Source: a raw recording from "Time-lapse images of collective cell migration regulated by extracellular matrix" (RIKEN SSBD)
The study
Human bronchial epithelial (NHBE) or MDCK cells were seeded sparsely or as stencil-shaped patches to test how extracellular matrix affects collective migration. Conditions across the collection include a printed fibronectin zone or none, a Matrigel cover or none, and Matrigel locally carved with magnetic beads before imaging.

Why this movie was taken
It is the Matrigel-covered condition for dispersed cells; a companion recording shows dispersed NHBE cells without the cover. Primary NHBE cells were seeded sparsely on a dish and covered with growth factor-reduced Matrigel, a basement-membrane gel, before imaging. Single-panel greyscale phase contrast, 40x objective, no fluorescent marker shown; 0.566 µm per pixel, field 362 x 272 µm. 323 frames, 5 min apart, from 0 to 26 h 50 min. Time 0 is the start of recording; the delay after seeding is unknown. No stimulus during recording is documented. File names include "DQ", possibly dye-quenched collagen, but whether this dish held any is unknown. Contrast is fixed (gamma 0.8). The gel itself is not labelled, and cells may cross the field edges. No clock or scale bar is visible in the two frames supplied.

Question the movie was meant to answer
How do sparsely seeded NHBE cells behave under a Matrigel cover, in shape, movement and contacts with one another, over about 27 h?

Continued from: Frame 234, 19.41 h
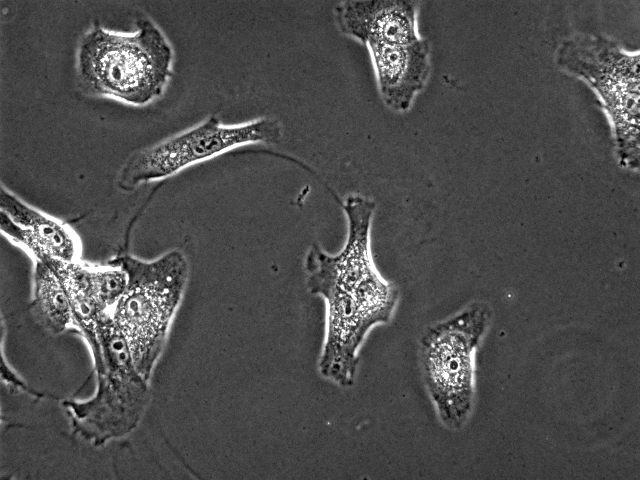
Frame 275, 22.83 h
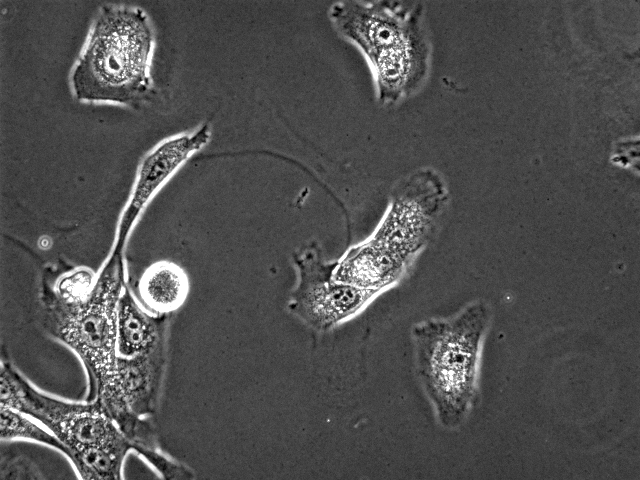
The crown cell has left along the old route to join the right-hand group, and the left-hand cluster is now recolonising that route. The crown cell touched the group's waiting arm at 20.00 h and had pulled in against it by 20.58 h. The curve then stayed intact with no cell on it for about an hour, showing that it needs no membrane under tension. By 22.25 h a cluster cell had extended up it, and by 22.83 h its nucleus lies well up the limb, trailing a thin process. The right-hand group instead led with a new lamella away from the arch and withdrew its lower end.

A cluster member has divided without leaving its neighbours. It was a sphere from 20.83 to 21.17 h; at 21.25 h a smaller sphere sat on a second compact body, and by 21.42 h two small cells lay side by side. They flattened within the cluster, bright clefts still marking their borders at 21.66 h. The cluster lost its upper-left branch by 21.66 h, where the cell recoiled and rounded, while the foot gained partners below. Another sphere at 22.83 h suggests mitotic rounding. A bright, lumpy body present since about 20.25 h may be a dying or blebbing cell.

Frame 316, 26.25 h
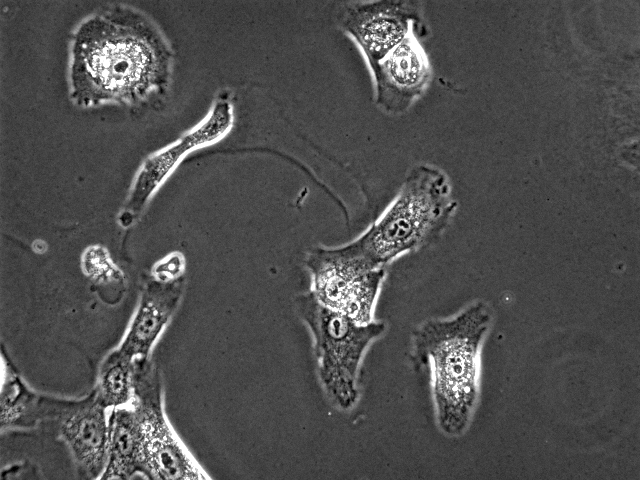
Cell division is now adding cells within the arch's route as well as at the cluster. The limb cell broke free by 23.08 h as its stretched tail necked off, leaving a fragment with no visible nucleus on the cluster. The cell shuttled along the route to touch the right-hand group at 24.00 h, then returned to the crown, compact and blebbing. It was spherical by 25.17 h and had split into two smaller, touching spheres by 25.58 h with no other free cell nearby, a clear division. The daughters respread end to end along the old curve, giving the narrow-waisted, roughly 90 µm body at 26.25 h. A new line parallel to the right limb suggests this traffic also widened the channel.

The sphere beside the cluster split into two touching spheres by 23.17 h, with a border between the flattening daughters by 23.41 h, confirming the mitosis I suspected. The cluster then withdrew while its arm blebbed and shed small fragments from about 24.42 h, and by 26.25 h it had regrown upward to reach one. The lumpy body, isolated since 24.42 h, neither migrates nor spreads, favouring a dying cell. The right-hand group stays joined and has lengthened downward.

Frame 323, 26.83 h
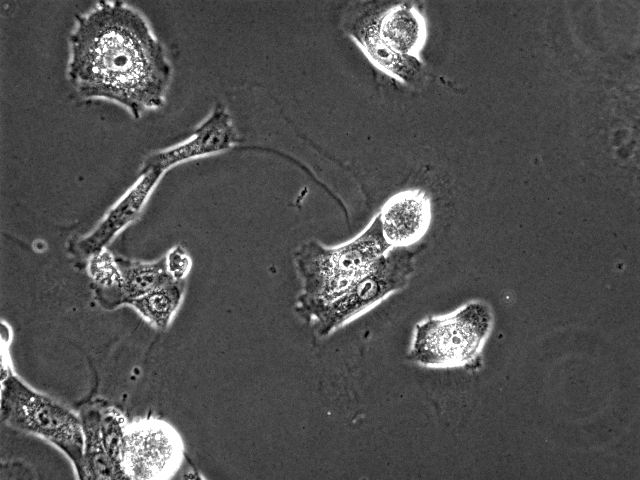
The cells end the recording still exchanging neighbours, and at least one is probably entering mitosis within its group. The upper cell of the right-hand group drew in its front and became spherical by 26.83 h, leaving fine retraction fibres but keeping its contact. Its dark nucleoli, clear at 26.50 h, faded as it rounded, which favours mitosis over contraction. One of the two topmost sisters had rounded by 26.50 h and lost its nucleoli by 26.58 h, so it too is probably entering mitosis, about 22 h after the division that produced it. The larger sphere in the lower cluster followed a break and rapid recoil, so contraction is equally plausible there.

The cluster's upper arm thinned and parted by 26.58 h. Its two cells, probably the sisters born beside the cluster, recoiled upward and packed against the lumpy body, which one daughter from the arch also reached. The arch daughters are now two slender bodies still joined at a thin waist.

Under the gel, these cells form dynamic strands along reusable routes, but no stable sheet assembles in this field.

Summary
Primary bronchial epithelial cells moved between dish and gel by stretch and release: lamellae advanced, rears stuck, then snapped in, probably through myosin contraction. At 0 h about a dozen cells lay mostly apart. Through 2 h they repolarised within minutes, and contacts often parted as fronts turned away, resembling contact inhibition. The neighbour and compact cell stayed joined far longer, probably through cadherins. By 5.50 h two multicellular strands had formed. They broke at narrow contacts and often rejoined along fine lines left by earlier cells, so short-lived adhesions still produced recurring groups. The strands joined at 8.33 h and formed an arch that broke by 12.50 h, was whole again by 13.58 h, and came apart at both ends between 18 and 19.41 h. Its curved line persisted and was recolonised by 22.83 h. Six divisions can be followed from sphere to two bodies, near 4.4, 9.1, 17.7, 21.3, 23.2 and 25.6 h, so the cells kept proliferating under the cover; other roundings were reversible contractions. At 26.83 h small groups, an end-to-end pair and single cells remained, several of them rounded.

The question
Under Matrigel, dispersed cells switched between elongated and compact shapes, moved in bursts of tens of micrometres, often reversed, and formed changing strands and clusters without making a sheet; cells covered about 20 to 28% of the field throughout. The movie answers this clearly as a description of one field: compare 0.00 h (scattered), 1.42 h (tethers and early contacts), 5.50 h (strands), 14.16 h (arch) and 26.83 h (small groups beside an empty curved line). In the uncovered companion recording, five cells with broad, flat lamellae joined into one group by 2.25 h and stayed largely cohesive; with newcomers, cells covered nearly half the field by 20 h, and no comparable lasting curved lines were seen in vacated areas. This suggests that the cover favours narrow strands and unstable contacts, but it is one field per condition with different starting numbers, and cells crossed the field edges. The gel is unlabelled, so gel guidance and cadherin adhesion remain inferences.

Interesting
1. The arch's curved line outlasted its cells and was reused. Cells may open lasting gel channels that act as a memory of traffic; deposited matrix or residue could also do this. In collagen, single fibrosarcoma cells make their own guidance cues by remodelling fibres (PMC8956187). Reuse is strongly supported, its cause only moderately. Fluorescent laminin, beads in the gel, or protease and contractility inhibitors could separate these.

2. The lone lower-right cell stayed within about 19 µm of its start throughout, and the upper-left cell also stayed local and ended broadly spread, while others travelled far. This could reflect intrinsic state, tighter confinement or lack of contacts. The difference is clear, its cause unknown. Tracking many cells, then staining for p63, keratins and senescence markers, would help.

3. The topmost cell divided at 4.42 h, and its daughters were still together at the end, when one of them had rounded again, so a cycle near 22 h is possible. Sisters may adhere better than strangers. Which cadherin acts could matter: in neural crest, E-cadherin suppresses contact inhibition of locomotion (PMC4552721). Confidence in the division is high, in sister adhesion moderate, since the field edge cuts them. Nuclear and E-cadherin reporters with lineage tracking would test it.

